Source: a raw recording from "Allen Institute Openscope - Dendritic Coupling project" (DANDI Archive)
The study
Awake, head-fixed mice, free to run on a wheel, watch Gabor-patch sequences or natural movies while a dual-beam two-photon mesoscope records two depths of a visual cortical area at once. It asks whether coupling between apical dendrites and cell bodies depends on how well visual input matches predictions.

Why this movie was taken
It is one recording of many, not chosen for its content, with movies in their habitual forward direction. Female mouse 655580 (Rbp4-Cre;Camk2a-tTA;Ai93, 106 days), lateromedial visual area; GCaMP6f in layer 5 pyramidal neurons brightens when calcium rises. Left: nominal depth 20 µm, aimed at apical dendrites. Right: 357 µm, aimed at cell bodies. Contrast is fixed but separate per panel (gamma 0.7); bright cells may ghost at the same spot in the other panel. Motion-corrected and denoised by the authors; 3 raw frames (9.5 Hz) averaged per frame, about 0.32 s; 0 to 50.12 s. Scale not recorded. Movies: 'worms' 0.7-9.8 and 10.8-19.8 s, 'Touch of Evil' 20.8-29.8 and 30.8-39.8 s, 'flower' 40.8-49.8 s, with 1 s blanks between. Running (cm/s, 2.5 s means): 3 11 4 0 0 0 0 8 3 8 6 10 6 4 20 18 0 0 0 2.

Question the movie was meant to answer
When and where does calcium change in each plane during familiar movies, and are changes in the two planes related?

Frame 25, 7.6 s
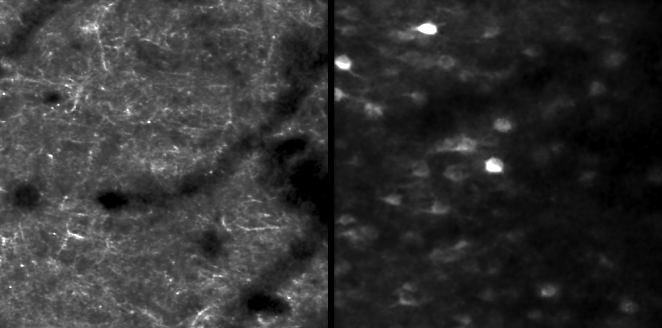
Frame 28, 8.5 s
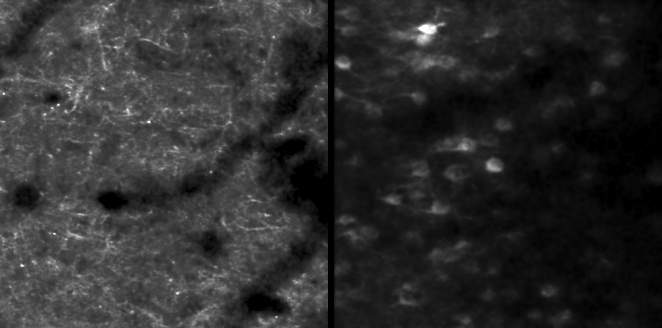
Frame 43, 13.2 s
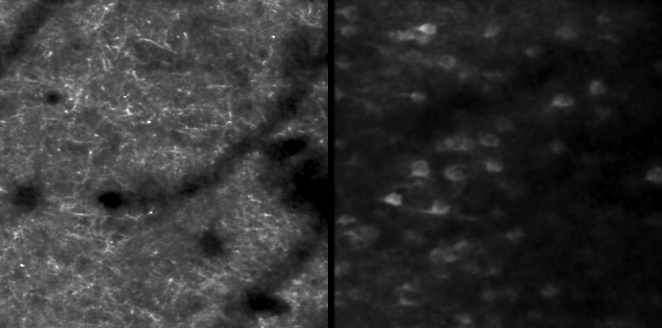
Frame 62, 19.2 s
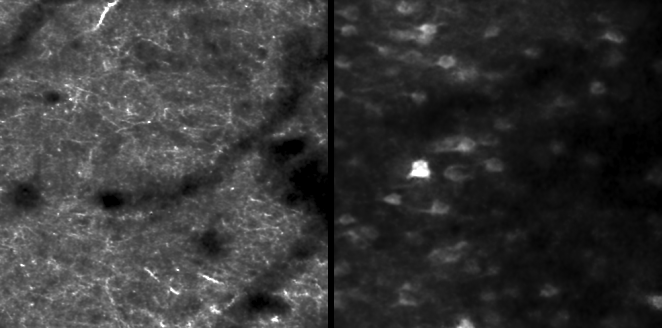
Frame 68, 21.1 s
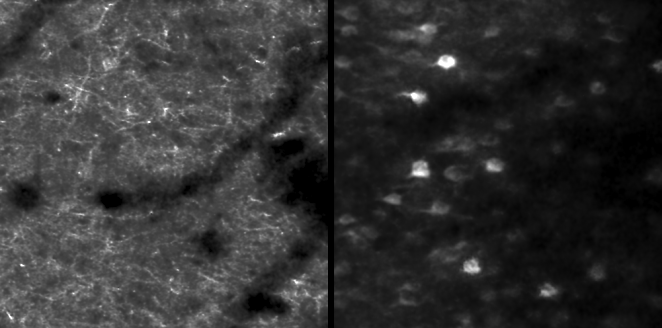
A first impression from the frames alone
The 7 s group repeats with very little timing jitter across three different movies. Seen: the noted group times (7.9, 17.7, 27.7, 37.8, 47.6-47.9 s), taken against clip starts, give latencies of about 7.2, 6.9, 6.9, 7.0 and 6.8-7.1 s, a spread close to the 0.32 s frame time. Some of these are peaks and others onsets, so the true jitter is not fixed. Established: internally timed intervals usually vary by a sizeable fraction of the interval. Inference: so little jitter at 7 s is tighter than expected from internal timing or anticipation of the clip end. It points to an external event shared by all clips, such as a cut, luminance step or rig event about 2 s before the end. A free-running 10 s rhythm that happens to match the stimulus cycle is not excluded, because every cycle here lasts about 10 s.

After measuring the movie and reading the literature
A few neurons fire 6.7 seconds into clips
In one mouse, 3 of 85 deep visual-cortex sites fired in all 5 film clips, and 6 of 85 in at least 4, about 6.7 seconds after the clip began, whichever of three films was playing; an unrecorded event tied to the clips is the likeliest cause but could not be tested.

What makes these cells fire is untested: no stimulus frames, rig log or eye video could be examined. What they do is clear. In LM, 3 of 85 deep sites rise in all five clips within a narrow window near 6.7 s, and 6 of 85 in at least four; at no other latency does any site do so in all five. The clips come from three films. Cells chosen on the two worms clips alone still fire in the other films (6, 3 and 6 of 7), where other sites do so 1-4% of the time. A pixel search with no cell selection peaks at 6.9 s, with a lesser group at clip onset and none in shifted controls.

Onsets average 6.74 s, SD 0.09 s over five clips. Simulated through the same 3-frame averaging, this fits a true jitter of up to about 0.2-0.3 s and makes 0.5 s or more improbable. So the first reader's 'very little jitter' holds, as a bound from five clips. Averaging did not create it. Image motion is small, at most 0.1 px in the deep-panel event windows, and running varied from 0 to about 20 cm/s. Denoising was not tested against raw data.

The repeat elsewhere is thin. In PM of the same mouse one site of 120 rises at 6.70-7.09 s in all five clips and a second in four; the looser group test gives p 0.02, but the strict rule gives 0 of 120 in all five and 1 of 120 in four. Two other mice show nothing significant. Because injected events of ordinary size were mostly missed there and in one Gabor movie, these absences neither support nor refute a display event.

An event tied to the clips remains the best inference (75%). A timer with 10% scatter would rarely look this steady. A free 10 s rhythm must also hold phase between the PM and LM excerpts, assuming one session. One LM and one PM cell that also answer some clip starts favour something visual. Against a simple brightness step, four of five LM cells ignore clip onset and offset; against a looping movie, the onset and 7 s patterns do not match.

Precise responses to one repeated film are known (PMC8397750). Left as new is only a latency shared by three films in a few cells of one mouse. Practical lesson: inspect the three clips for a common change near 6.5-6.7 s, and use reversed clips, where a film-bound event should move to about 2.3 s.

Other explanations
1) Learned elapsed-time or clip-end signal, about 12%. For: same cells across films, silent at clip transitions, absent in other mice. Against: a timer scattering by 10% (0.67 s) would give the measured SD in about 0.1% of simulated sets; even 3-4% scatter (0.2-0.3 s) is tight for timing (established knowledge, no timing paper opened for the figure); responses cluster near 7 s rather than tile the clip.
2) Free-running 10 s rhythm, about 5%. Five intervals near 10 s cannot exclude it. Against: PM, recorded 6001 raw frames earlier IF it is the same session (same mouse and age; session id not shown), has the same phase within 0.1-0.2 s; no such group in Gabor clips, but sensitivity was low, and the matched LM sites show only small or irregular events there.
3) Running, about 2%: events occur at rest and at about 20 cm/s. Twitches, pupil and saccades untested.
4) Imaging, averaging or denoising artefact, about 3%. Averaging 3 frames does not manufacture low jitter when true jitter is large; registration is stable; somata have calcium-like decay. The authors' denoising could smooth time courses but is not expected to create clip-locked events (inference, untested on raw data).
5) Chance from a chosen excerpt, about 1%: this excerpt was not chosen for content, nulls gave 0, and held-out clips agree. Remainder unknown.

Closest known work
Nearest opened: PMC8397750 (passages): mouse V1 excitatory cells, a 30 s Touch of Evil clip said to have no cuts. Same: sparse episodes precise in time over repeats. Differs: one film. Left as new: only the shared latency across three films, in few cells of one mouse. If the 9 s clip comes from that scene, a cut in it is unlikely.
PMC13496207 (passages): elapsed time carried by post-stimulus ramps in layer 2/3 of PM and PPC, 0.5-2.5 s intervals. Differs: ramps, not a sharp group at 6.7 s.
Abstracts only: PMC9905016, sound-evoked mouse V1 activity predicted by small movements, a route for a rig sound, though stereotyped across neurons; PMC10849505, V1 activity at expected times after sequence training; PMC10192216 and PMC10860604, other OpenScope studies of somata and apical dendrites.

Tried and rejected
Movie looping at 6.67 s: not supported. Light leak: no consistent step, weak test. Same-spot crosstalk for two superficial sites and running: rejected. Three-clip criterion in other mice: not significant. Strict 5-of-5 rule in PM: 0 of 120, counts against a strong PM repeat. My earlier 1-2.5% jitter figure was too tight for 5 clips and is replaced by at most about 3-4%. A check failed and was rerun as a check. Clip-start onset fits in a check were unreliable and are not used.

